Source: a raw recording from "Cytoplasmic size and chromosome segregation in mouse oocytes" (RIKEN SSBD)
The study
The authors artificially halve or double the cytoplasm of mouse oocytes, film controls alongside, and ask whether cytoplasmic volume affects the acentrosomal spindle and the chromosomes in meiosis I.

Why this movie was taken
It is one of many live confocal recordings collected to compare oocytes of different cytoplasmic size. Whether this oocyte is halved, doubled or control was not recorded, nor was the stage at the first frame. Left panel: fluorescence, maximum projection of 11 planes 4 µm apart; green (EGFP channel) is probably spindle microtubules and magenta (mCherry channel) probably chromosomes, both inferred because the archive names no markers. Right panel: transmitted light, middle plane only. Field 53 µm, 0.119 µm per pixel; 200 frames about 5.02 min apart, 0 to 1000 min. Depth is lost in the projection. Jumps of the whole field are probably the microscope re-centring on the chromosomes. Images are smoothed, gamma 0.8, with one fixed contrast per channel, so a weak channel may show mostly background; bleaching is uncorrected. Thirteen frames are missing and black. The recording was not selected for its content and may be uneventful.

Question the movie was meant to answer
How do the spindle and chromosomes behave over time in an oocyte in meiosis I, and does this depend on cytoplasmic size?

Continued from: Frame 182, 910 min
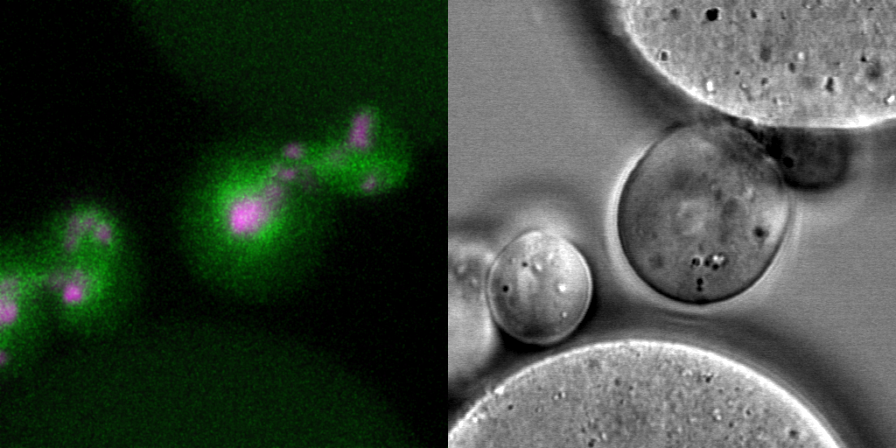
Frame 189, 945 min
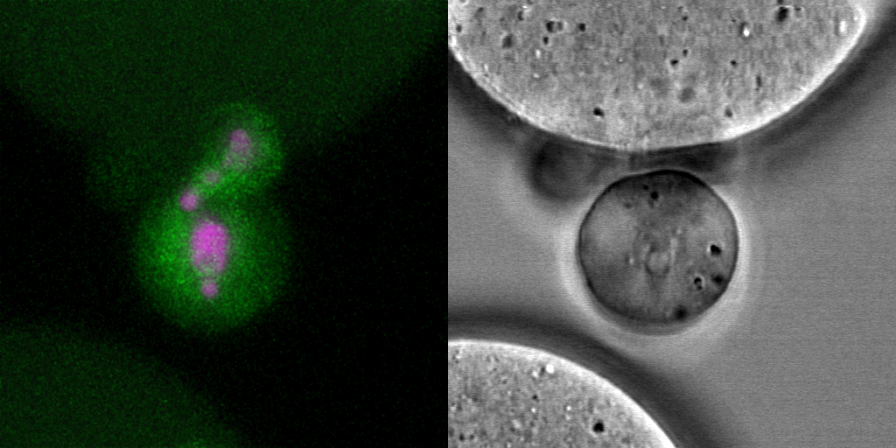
The larger daughter keeps its revived microtubule array, which spreads through more of the cell rather than disassembling. Marker signal beside its main chromatin is about as strong at 945 min as at 910 min. From about 915 to 935 min the halo broadens and the outlying cytoplasm brightens modestly, falling back by 945 min. The M-phase-like state I proposed has therefore probably persisted, with microtubules less tightly focused on the chromatin; rotation could also change how the halo looks.

The main chromatin mass grows from about 4 µm wide to an oval about 7 µm long, probably by taking in the nearest chain members or loosening, although rotation complicates this. A lobe appears on its far side by 925 min and looks nearly separate at 945 min. The chromatin may be fragmenting, and it is not forming a plate. A roughly 4 µm rounded outline seen beside it could be a small nucleus, but a vacuole would look similar.

The smaller daughter keeps a weaker microtubule band, with chromosomes still strung toward the neck. Its marker now nearly matches its sister's, as expected if the array and cytoplasm are continuous.

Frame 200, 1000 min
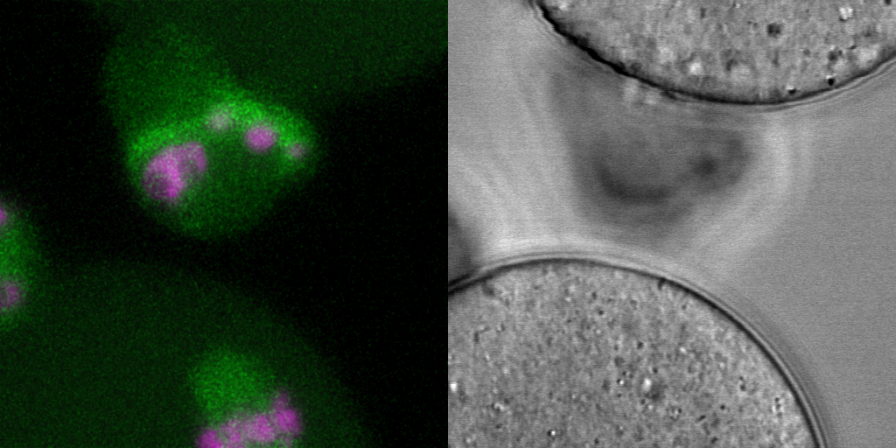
The divided polar body ends without a bipolar plate, still holding microtubules that shift toward the smaller daughter's far end. Signal there rises by about 40% between 950 and 975 min, forming a bright focus, while that beside the main chromatin falls by roughly a fifth by 1000 min. By then an arc with strung chromosomes runs along the cortex to the main chromatin mass. Redistribution or regrowth under residual M-phase activity is plausible, though a change of depth may contribute. The cleft looks shallow at the end, fitting further fusion or rotation. A dimmer lobe with no evident chromatin also comes into view beside the parent oocyte from about 950 min and abuts the pair at 1000 min; whether it is a bleb of the same cell is unresolved. The chromatin's far lobe rejoins the main mass, weakening my fragmentation claim. The small outline I called a nucleus or vacuole stays with the chromatin at 955 min, favouring a chromatin-associated structure.

The neighbouring oocyte instead holds a bipolar spindle about 22 µm long, with chromosomes gathered into a plate about 12 µm long by 990 min. It lies near the cortex, consistent with metaphase II and, from other work, Emi2-dependent arrest. The contrast suggests that the polar body lacks full control of assembly and arrest, but one oocyte of unknown size class cannot show whether cytoplasmic volume is responsible.

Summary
Meiosis I halves the oocyte's chromosome set using a spindle built without centrosomes, from chromatin and microtubule-organizing centres. This oocyte began with an intact germinal vesicle (0 min), which broke down by 10 min. Microtubules gathered around the presumed bivalents, forming a ball and then a spindle about 31 µm long by 146 min, which shortened to about 25 µm as chromosomes reached the equator (191–251 min). Anaphase I began at 377–382 min, presumably after APC/C activated separase, with the spindle lying along the cortex. It then swung outward and cytokinesis produced a polar body 20–25 µm across (452 min).

By 477 min microtubules were reassembling around condensed chromosomes in both cells, as expected on entering meiosis II. The polar body formed no stable bipolar plate: it indented by 608 min and furrowed clearly by 623 min, and its two parts then apparently exchanged lobes, microtubules and chromatin through 1000 min. The recording followed the polar body, so the original oocyte's later fate is uncertain. A neighbouring oocyte became bipolar by about 633 min and ended with a metaphase II-like plate.

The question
The movie partly answers the first half. Spindle assembly, elongation, shortening, gradual alignment and separation can be followed in one oocyte (10–462 min), with anaphase about 6 h after envelope breakdown. Chromosomes spread along the spindle at 357–377 min, but this matches a tilt of roughly 30° just before anaphase. No lagging chromosome was evident at 452 min; the projection cannot establish correct segregation.

It does not answer whether cytoplasmic size matters. The size class was not recorded. The visible outline fits a circle about 55–60 µm across, against about 70 µm implied for intact mouse oocytes (PMC6168559), which hints at a halved oocyte; but only part of the outline is seen, in one plane that may miss the widest section. The disordered polar body is no substitute for a halved oocyte, because it differs in contents, stage and origin. An answer needs timing and alignment measured across many halved, control and doubled oocytes.

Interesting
1. The polar body furrowed around scattered chromosomes (603–688 min). It may lack effective Emi2-dependent arrest or pole organisation. In another recording from the same day a polar body of similar width held a central plate with a few chromosomes near the poles and was still undivided at the end, so division is not inevitable. The furrowing is fairly certain, the cause speculative; phototoxicity is possible. Image cyclin B1 and Emi2 reporters, restore Emi2, and repeat at lower light dose.

2. Its two parts apparently merged again. A lobe joined the larger part (769–779 min), and at 859–899 min the smaller part's array extended to previously bare chromatin, where the marker more than doubled while the smaller part dimmed by a third. The larger part's remaining cytoplasm barely brightened, so free mixing is not shown. M-phase factors may have crossed too. I am moderately confident of continuity, less of CDK1 transfer. Test with a membrane label, photoactivated cytoplasmic tracer and CDK1 sensor.

3. The anaphase spindle lay along the cortex, the nearby membrane creased within about 10 min, and the spindle then swung outward (382–412 min). Elsewhere, spindles that divide parallel to the cortex furrow early and can split the oocyte nearly in half unless one pole anchors and protrudes (PMC6168559). Here the polar body's width is near 44% of the oocyte's, close to the normal 40–43% (PMC7341875), so the late swing may have rescued asymmetry. The geometry is fairly clear, the rescue only plausible. Correlate three-dimensional spindle angle at anaphase with polar body volume, then perturb actin or spindle positioning.

